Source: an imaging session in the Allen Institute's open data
# A motor cortex neuron kept earning water while its network fell quiet

For twelve minutes, one neuron in a mouse's motor cortex controlled a water spout. Mice in this task usually learn within minutes to make the chosen neuron more active. Here the neuron's burst rate halved, and the cortex around it sank back to its resting level. The mouse still collected 60 rewards in 76 trials.

For three minutes after the task became hardest, the neuron burst almost only when the surrounding network was active. Before and after, it burst with little regard to the network. Late in the session, a burst often moved the spout while the cortex was quiet, and the network followed about half a second later, probably as the mouse reacted. Much of the neuron's apparent performance came from the apparatus.

## The circuit and the experiment

Layer 2/3 of motor cortex combines sensory, thalamic and frontal input and passes it to the deeper neurons that command movement. Its excitatory cells were imaged here 120 µm below the surface of primary motor cortex, 58 times a second, in a head-fixed male mouse nearly seven months old. They carried the calcium indicator jGCaMP8s, which brightens when a cell fires. Besides the chosen cell, called the conditioned neuron, 259 neighbours gave clear calcium events. The neuropil, the mesh of axons and dendrites between the cell bodies, gave a measure of overall local activity.

Each trial began with a tone and the spout out of reach. Whenever the conditioned neuron's brightness, including any glow from nearby tissue, exceeded a fixed threshold, the spout stepped closer, faster for a brighter signal. About thirteen steps within ten seconds made a hit, and a lick then released water. After a reward, the next trial waited until the signal had fallen below threshold. The gain, meaning spout speed per unit of brightness, changed three times. It fell to 31% of its starting value at trial 15 and to 24% at trial 26, then returned to 80% at trial 61. Short rest recordings preceded the task.

Other work sets the expectation. In this task, Daie and colleagues (bioRxiv, 2026) found that conditioned neurons raised their activity about 2.2-fold by the fortieth trial, while most neighbours changed little. All other numbers below come from this one session, in a mouse whose earlier training and thirst are unknown.

## 1. The conditioned neuron won rewards without firing more or on cue

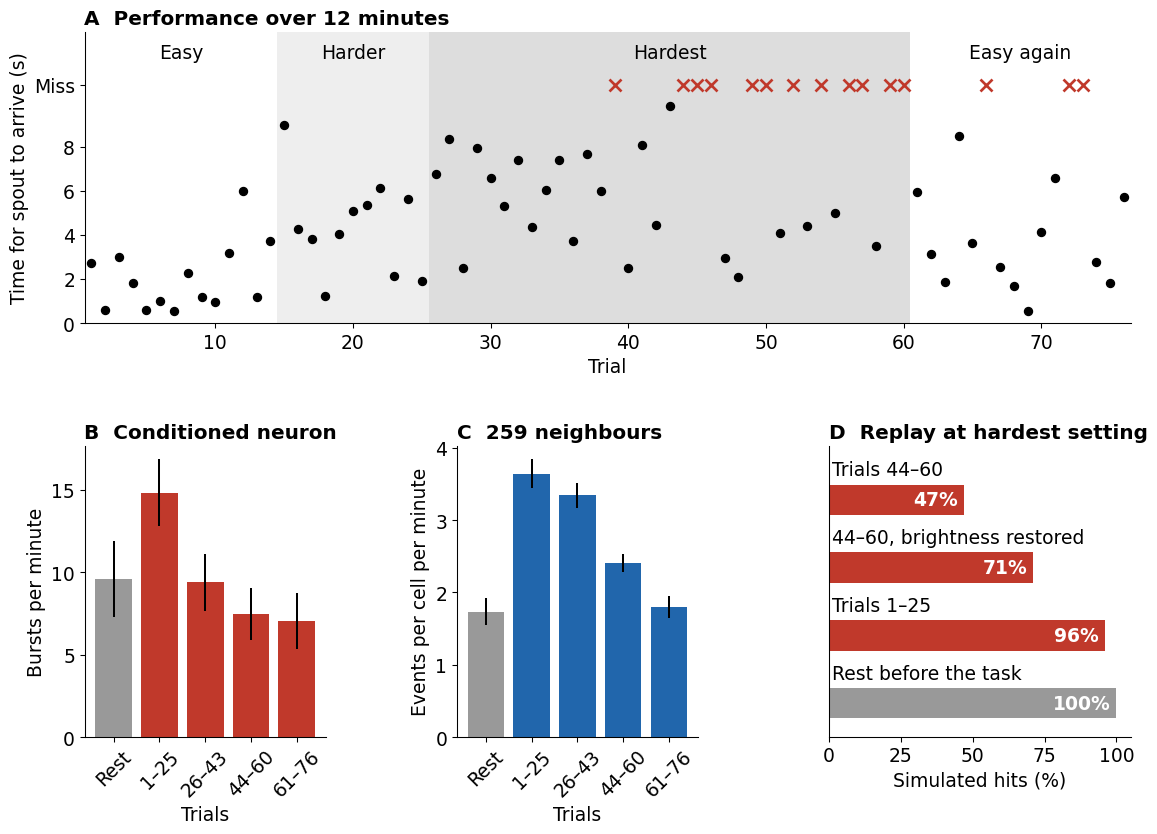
The conditioned neuron fired in large, fairly uniform events, 123 in all. A typical one roughly doubled the cell's brightness and fell halfway back in 0.4 s. They are called bursts here because their size suggests several spikes each.

The first 38 trials were all hits (panel A), but the neuron's rate went down (panel B). It burst 14.8 times a minute in trials 1–25, 9.4 times in trials 26–43 and 7.3 times afterwards. Two rest recordings of about 50 s gave 7 and 12 bursts a minute, and another ten seconds held seven bursts, so even the early rate was not clearly above rest. The bursts kept their size, ending about 5% larger than they began, so the cell was not simply fading from view.

Nor did the neuron fire when firing paid. It burst 9.4 times a minute while the spout could be moved and 11.0 times a minute between trials. The two seconds after trial start held no more bursts than chance predicts.

A simulation of the spout makes the point directly. Fed the neuron's recorded signal, it reproduced 75 of the 76 outcomes. Moving the trial starts to random nearby times changed nothing: there were 59 hits in 73 trials either way. The signal recorded at rest won every simulated trial even at the hardest setting (panel D).

Much of that success did not even require bursts, because the threshold lay barely above the cell's resting brightness. With their bursts cut out, the two rest recordings still won every trial at the easiest setting, and 55% and 94% at the hardest. A plausible reason for the absence of learning is that the first six minutes held no failure to correct.

## 2. The run of misses came from fewer bursts and a dimmer cell

As the gain fell, the median time to a hit rose from 1.5 s to 4.3 s and then, in trials 26–43, to 6.6 s. Most of that slowing was imposed: the activity of the first 14 trials, replayed at the two lower gains, took 4.0 and 5.1 s. Then, with the setting unchanged, success dropped from 17 of 18 trials to 6 of 17 in trials 44–60.

Early on, the signal between bursts lay above threshold a fifth of the time. Flicker, glow from surrounding tissue and the tails of earlier bursts could all nudge the spout forward. These free steps came nearly three times as often when the network was active. Five of the first ten hits came with no burst during the trial or in the second before it.

By trials 44–60 the brightness between bursts had dropped by 13%, and free steps came much more slowly. Replayed at the hardest setting, this stretch won 47% of simulated trials, whereas the activity of trials 1–25 won 96%. Restoring only the lost brightness raised the score to 71%.

Roughly half of the shortfall thus came from the sinking baseline, and the rest probably from rarer bursts. Bleaching, a slight change of focus and less background firing could each have lowered the baseline. Whichever it was, the task became harder than its settings said.

## 3. The network switched between two states and drifted back to the quiet one

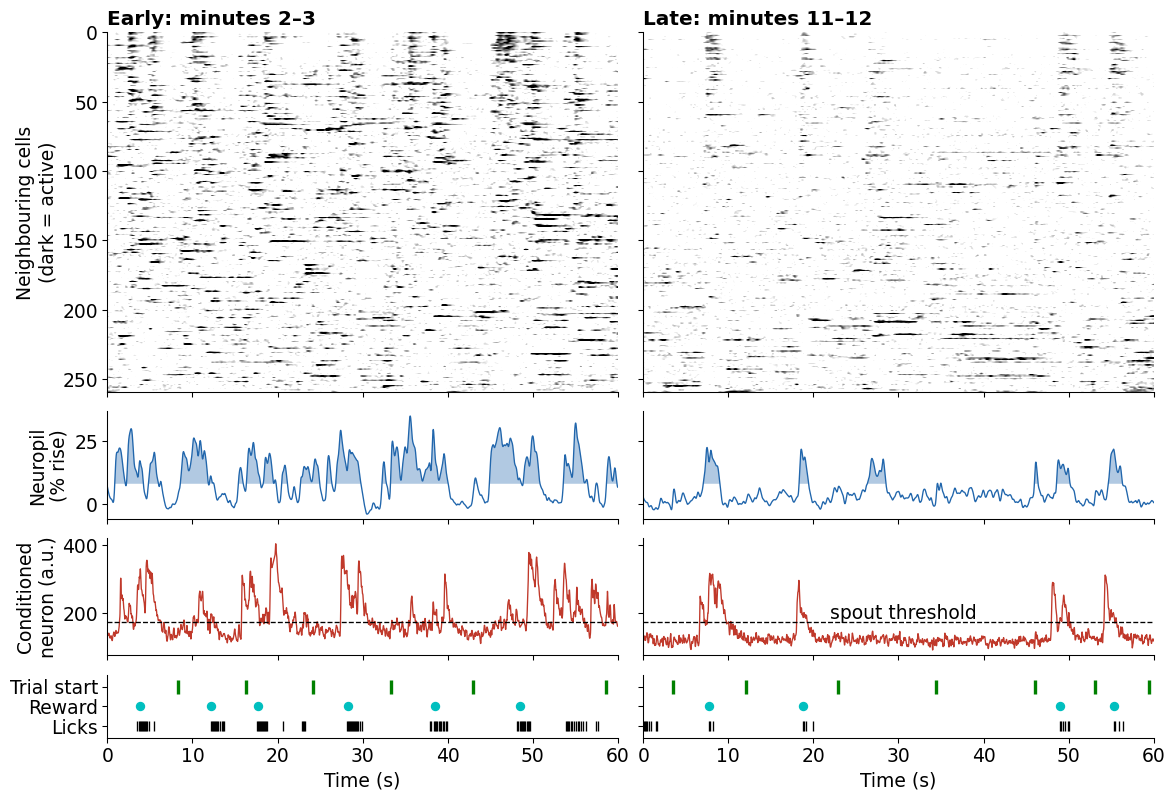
The neighbouring cells alternated between quiet spells and shared bouts of activity, which typically lasted one to two seconds. The figure shows one early and one late minute, with bouts shaded in blue. A bout is a period when the neuropil is more than 8% brighter than its quiet level.

During bouts the average cell produced 5.0 calcium events a minute, against 1.3 in quiet. Of the 259 cells, 160 had reliably more events in bouts, and under a tenth had reliably fewer.

Bouts probably accompany body movement. The brain jittered twice as much during them even when the mouse was not licking, and licking filled only about a third of bout time. The events themselves are unlikely to be jitter, since there were 9,170 upward events and just one comparable downward one.

Bouts filled 16% of a single 55 s rest recording, 57% of trials 1–25 and 23% of the last 16 trials. The average event rate followed, from 1.7 to 3.6 and back to 1.8 per cell per minute. Three quarters of the cells slowed. Firing in quiet spells changed little, from 1.5 to 1.2 events a minute. The network mainly lost bouts, and the remaining ones weakened only modestly.

Slow optical drift did occur. The typical cell's resting brightness fell by about 9%, much of it shared with the surrounding tissue, and the cells that dimmed most lost the most events. Yet those same cells had been just as inactive at rest, before the dimming. A change of state explains the decline better than drift does, though drift may contribute.

Such states are known to involve neuromodulators. In the deep layers of motor cortex, noradrenaline is needed for the extra drive that some cells receive during movement (Schiemann and colleagues, Cell Reports, 2015). Waning drive of that kind is a reasonable guess here.

## 4. The start of a trial lost its power to rouse the network

In trials 1–25, the tone and the withdrawal of the spout raised neuropil brightness by 9.5% within about a third of a second. Between half a second and one second after the start, it was still up by 7.6%. In the last 16 trials, the first jump was 3.9% and the later part only 1.1%. Both sets count only trials that followed a hit, so the spout had the same distance to withdraw.

Cell bodies shared in the response, but thinly. Only a small minority responded reliably on their own. Yet through trial 43, the population's event rate rose from 2.0 to 3.4 per cell per minute in the first second of a trial. From trial 44 it did not rise at all.

The mouse changed too. Comparing the first and last easy blocks, licks in the two seconds after reward fell from 12.2 to 7.8. The delay from spout arrival to the rewarded lick grew from 0.12 to 0.21 s.

The start signal evidently still reached motor cortex but no longer set off a lasting bout. This looks like disengagement, which in other mouse tasks tracks arousal (Hulsey and colleagues, Cell Reports, 2024). Satiety, drowsiness and discouragement after misses would all fit. Hits returned when the task was eased, 13 in 16 trials, but the network's activity did not.

## 5. The conditioned neuron briefly followed the network, and later its bursts often came first

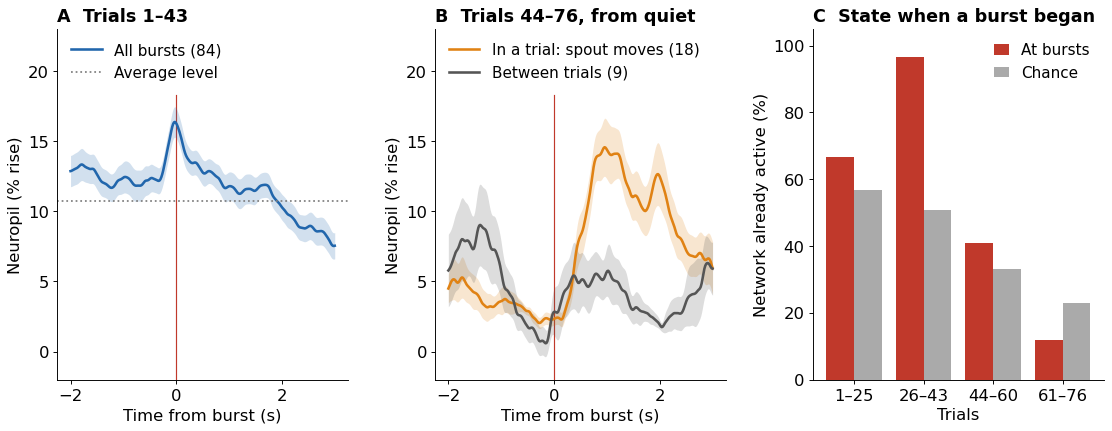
In trials 1–43, 65 of 84 bursts (77%) began while the network was already active, against 54% expected by chance (p < 0.001). Neuropil far from the neuron began a further rise about 0.3 s before the burst (panel A).

Only one stretch showed this clearly (panel C). The link was weak in trials 1–25, at 67% against 57%, which could be chance. In trials 26–43, just after the task became hardest, 29 of 30 bursts began in a bout, although bouts filled only half of the time. The neuron had hardly changed its rate in bouts, from 16 to 17 bursts a minute. Instead it nearly stopped bursting in quiet, from 12 a minute to fewer than 2. Stronger inhibition or weaker input between bouts is one guess at the cause.

From trial 44, a boundary chosen after seeing the run of misses, the link disappeared. Only 11 of 39 bursts (28%) began in a bout, and chance was 29%. The neuron now burst seven or eight times a minute in either state, so most bursts met a quiet network simply because the network was mostly quiet.

These bursts brought most of the late water, and the network came second (panel B). Eighteen arose from a quiet network during a trial. The spout took its first step a median of 0.14 s later, and the network became active at 0.46 s, as the brain began to jitter. Sustained activity followed 15 of these 18 bursts, but only 12% of quiet moments without a burst. Ten of the 15 brought the spout within reach in about a second, so much of this activity accompanied drinking, although it began before the first lick.

Bursts that could not move the spout provide a natural control. Sustained activity followed only 2 of 9 late quiet bursts between trials (p < 0.02 against those within trials), and 1 of 10 during rest. Most of the nine came soon after a reward, so the comparison is imperfect. Still, a burst alone seems too little to start a bout. The likely path ran outside the brain: the burst moved the spout, the mouse heard or felt it coming, and its reaction activated motor cortex.

## 6. Late rewards recruited a different mix of cells

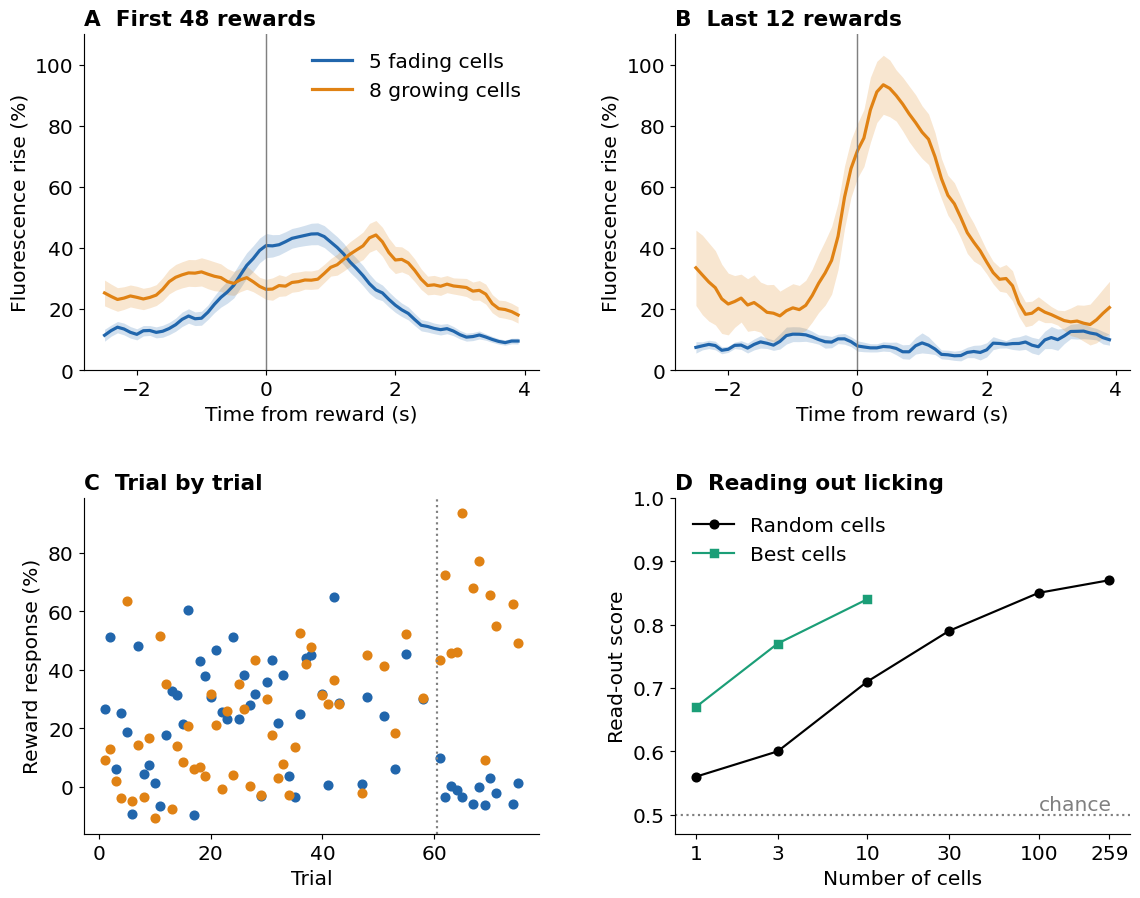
Reward engaged more individual cells than trial start did. Sixty cells were reliably more active in the second before it and 67 in the two seconds after it. With 24 in both groups, that makes 103 cells, or 40% of the population.

The cells active after reward did not simply fade together. Over the last 12 rewards, five of the 67 lost their response entirely, from 25% above their usual brightness to none. Eight others nearly tripled theirs, from 20% to 57% (panels A–C). These eight had earlier peaked about 1.7 s after reward, and now peaked within half a second. Their growth was gradual, whereas the five fell almost silent as the easy setting returned. The brain shifted briefly at about that time, but both groups kept their brightness relative to the surrounding tissue to within a few per cent, which argues against lost focus.

The change was not a product of picking extreme cells. Growing cells chosen on half of the trials went from about 19% to 47% on the other half, and fading cells from about 25% to 8%. Across all cells, the pattern at the last rewards correlated only 0.39 with the pattern at the first 25. It correlated 0.59 within the early period and 0.86 within the late one, so the late pattern was both different and more consistent.

The rewards themselves now came in a different state. From three seconds to one second before the first 48, the network was active 70% of the time, against 19% before the last 12.

The eight growing cells were scattered across the field yet fired together, with an average correlation of 0.38. Unlike the fading five, they also joined bouts without licking, including bouts at rest when no water was given. They are therefore unlikely to signal reward as such. One guess is that they accompany a shift of posture, which an attentive mouse made after drinking and a resting mouse had to make in order to drink. A change in movement could explain this turnover without any synaptic learning.

## 7. Firing was sparse, but a few dozen cells revealed licking

The median neighbour produced 2.1 detectable events a minute, and the middle 80% of cells ranged from 0.8 to 5.9. A typical event raised brightness by 80%. In an average second, only 5% of the cells began one. The busiest tenth supplied 29% of all events, so activity was shared fairly widely. The conditioned neuron, at about ten bursts a minute, was an unusually busy cell. These counts leave out cells too quiet to detect and probably miss many single spikes.

The median pair of cells correlated at 0.12, and not at all once the shared neuropil signal was removed. Well under 1% of pairs correlated above 0.5. Apart from their common bouts, most cells fired largely independently.

Licking could be read from these cells in stretches of the recording not used for fitting (panel D above). The score is the probability of ranking a licking moment above a non-licking one, so 0.5 is chance. One random cell scored 0.56, ten scored 0.71, thirty 0.79 and all 259 scored 0.87. Ten well-chosen cells reached 0.84, nearly matching a hundred random ones.

This was more than general activation. Average neuropil brightness scored 0.66 and brain motion 0.63, and the cells still scored 0.85 when only bouts were considered. The pattern was not confined to cell bodies, since the separate patches of neuropil around them together scored 0.88. Different cells apparently join different kinds of bout, as expected if a common drive raises excitability while more specific inputs select who fires. Because licking, spout arrival and water nearly always coincided, the cells could be reporting any of the three.

## What the session suggests

This patch of layer 2/3 was governed mainly by how often it entered its active state. Early in the task it was about twice as active as at rest, and within twelve minutes that difference had gone. The conditioned neuron was tied to the active state for about three minutes, but otherwise also burst without it, and those bursts kept the water coming.

One short session cannot show that this mouse or this neuron was unable to learn. With no measure of pupil size or posture, the roles of movement and arousal remain inferences. The session does show that a high hit rate can occur without the neuron firing more or on cue. It also suggests that cortical activity before a reward can be a reaction to the interface.

